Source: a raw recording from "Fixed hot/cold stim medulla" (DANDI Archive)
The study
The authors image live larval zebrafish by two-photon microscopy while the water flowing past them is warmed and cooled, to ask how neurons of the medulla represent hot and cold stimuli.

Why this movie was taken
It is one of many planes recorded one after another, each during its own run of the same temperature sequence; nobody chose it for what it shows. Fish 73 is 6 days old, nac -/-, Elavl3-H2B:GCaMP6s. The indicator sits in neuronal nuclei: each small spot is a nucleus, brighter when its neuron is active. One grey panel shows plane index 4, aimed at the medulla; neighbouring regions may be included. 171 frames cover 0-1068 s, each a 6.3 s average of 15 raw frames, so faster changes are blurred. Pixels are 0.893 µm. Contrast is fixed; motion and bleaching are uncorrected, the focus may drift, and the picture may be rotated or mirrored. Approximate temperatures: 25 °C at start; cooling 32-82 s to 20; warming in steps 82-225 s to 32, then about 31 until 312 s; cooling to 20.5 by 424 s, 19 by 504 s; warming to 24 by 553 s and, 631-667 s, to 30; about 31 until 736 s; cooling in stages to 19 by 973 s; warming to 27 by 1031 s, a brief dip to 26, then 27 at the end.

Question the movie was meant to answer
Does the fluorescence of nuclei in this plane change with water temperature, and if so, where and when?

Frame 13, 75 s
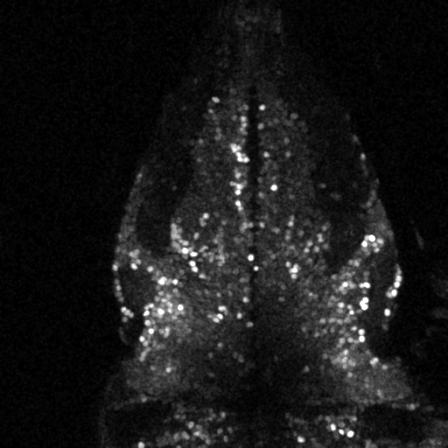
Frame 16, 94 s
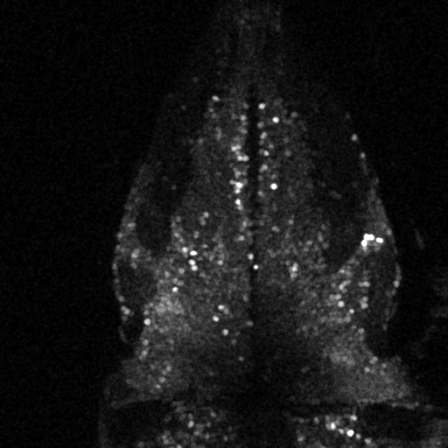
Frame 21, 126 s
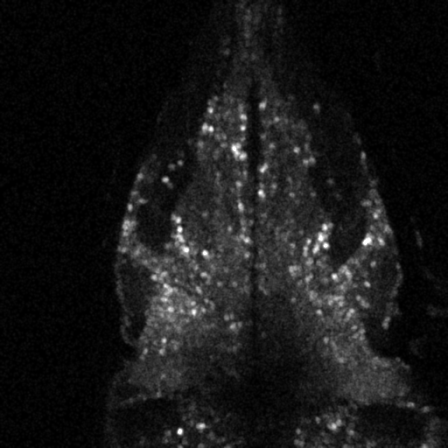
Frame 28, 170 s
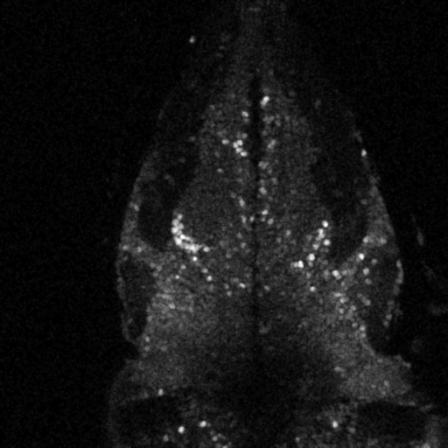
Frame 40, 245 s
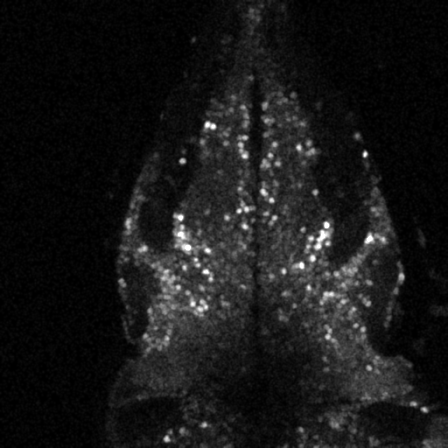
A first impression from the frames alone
Cluster activity depends on thermal history: active near 25 °C on the way down, nearly silent near 21-22 °C on the way up. Seen: many cluster nuclei are bright at 383 s and nearly dark at 528 s, although the water is colder at 528 s. The earlier notes also found them dimmer at 113 s than at 31 s, near the same temperature. Established: nuclear GCaMP6s decays slowly, which would keep cells bright during rewarming, the opposite of this result. Inference: the cells may combine cold level with direction of change, compare temperature with recent warmth, or be actively inhibited by warming. A fixed cold threshold does not explain the pattern.

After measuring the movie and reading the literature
Fish cold neurons favour cooling over warming
In two larval zebrafish, about nine in ten cold-responsive brain neurons were brighter at 22 °C while the water cooled from 31 °C than when it warmed again, and more than half faded while the cold was held, so their signal depends on recent temperature as well as present temperature.

What could not be tested comes first: no thermometer at the fish, no axial position, no matched ramps, and no behaviour were supplied, and only two fish count. The mechanism is therefore open.

The first reader saw many cells lit at 383 s and dark at 528 s, although the water was then colder. The pixels bear this out. In the clusters and midbrain border, 122 cold-responsive nuclei chosen without that cycle average 1.98 and 0.62. At a matched 22 °C in that cycle, 113 of 122 are brighter on cooling than on warming; 78 of 122 are so in all three cycles. The loop is small in cycle 1, where the reader's literal comparison fails.

Cold cells elsewhere in the field behave alike, so the clusters are not special. The loop recurs in three other planes of this fish and in one plane of another: with the main movie, 1,397 of 1,575 cells. A third fish flips between two field-wide states and its cells do not fade during the hold.

Averaging to 6.3 s cannot reverse the loop, and indicator decay would give the opposite one. A focus change is unlikely, because non-modulated nuclei in the clusters keep a ratio of 1.00, but axial drift was not measured. The strongest rival is a recorded temperature lagging the fish by 15-25 s. It closes much of the loop, especially in tonic cells. It cannot make activity fall while water still cools, as happens on average during the cold hold: 93 of 122 cells fall, 65 by over 30%, though 24 rise, and the effect is weaker in cycle 3. Against any time shift, an adapting model predicts held-out cycles better in 101 of 122 main cells and 308 of 362 over five movies; simulated shifted and adapting cells were sorted correctly. Much single-cell variance stays unexplained. An apparent rate effect was withdrawn as confounded.

I infer adapting cold coding, mixed with more tonic cells. Whether warming also inhibits the cells is unresolved.

The record states no result and no paper was found. The nearest paper opened shows mouse lamina I cooling responses declining in sustained cold, and cites change-sensitive spinal cold cells. Insect cold receptors are inhibited by warming. Key zebrafish imaging papers could not be opened. What is left as new is a counted case in larval zebrafish brain of a known sensory property, and probably part of what the authors set out to measure. Matched ramps and long holds with a thermometer at the fish would decide it.

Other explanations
1. Recorded temperature lagging the fish by ~15-25 s (15% as sole cause; plausible part contributor). For: isotonic R2 rises from 0.67 to 0.81 at -20 s; tonic cells fit well. Against: cannot make activity fall while water still cools; loses in 308 of 362 cells. Untested: no thermometer at the fish.
2. Temperature-linked focus change (5% as sole cause). For: lateral drift follows temperature, texture correlations do fall somewhat in the cold (0.72 in plane 7), and fish 71 may be dominated by it. Against: flat nuclei in the clusters unchanged, sharp landmarks, same sign in four planes. Axial position was not measured.
3. Indicator decay (<1%): predicts the opposite loop.
4. Bleaching, rundown or temperature-dependent GCaMP brightness (<3% for the loop): neighbouring flat nuclei do not change. It does affect comparisons between cycles.
5. Active inhibition by warming (about 30% as an added contributor): cannot explain the fall during the hold, could sharpen the switch-off. Not separable here.
6. Arousal or motor state (5%): behaviour was not supplied; similar timing in repeated runs argues against it.

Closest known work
PMC8374708 (passages read) is the nearest opened. Same: mouse lamina I cooling responses decline when cold is held. Differs: spinal cord, fast ramps, and response size set mostly by end temperature. It cites Ran et al. (not opened) as finding that spinal cold responses follow change rather than absolute temperature. What is left as new is the larval zebrafish hindbrain and midbrain border, slow ramps, and per-cell counts.
PMC4843090 (passages read): insect cold receptors excited by cooling and inhibited by warming.
PMC12151342 (passages read): larval zebrafish swim initiation depends on temperature and its derivative; no new imaging of cold cells.
PMC10624821 (abstract opening only): Drosophila thermosensory ON responses track change independent of absolute temperature.
Not comparable: Haesemeyer 2018 (PMC5985529) is not in the open collection, and the id tried for Palieri 2024 returned an unrelated paper. These are the most likely places for a zebrafish precedent.

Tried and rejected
- Registration failed in a check and returned nothing; redone in checks.
- Fixed monotone temperature function, R2 0.67; rejected. Single time shift, R2 0.81; rejected as sole cause.
- Rate dependence at matched temperature: withdrawn, because it is confounded with the 1.64-fold fall in peaks between cycles and with a time shift.
- Two discrete classes: adaptation index in cycle 2 weakly predicts cycle 3 (rho 0.27, medians 0.82 and 1.01); not claimed.
- Cells brighter on rewarming: 38 in cycle 2, not clearly repeated in cycle 3; not claimed.
- Lateral drift as a thermometer: mechanical lag unknown.
- Fish 71 as replicate: field-wide states; rejected.

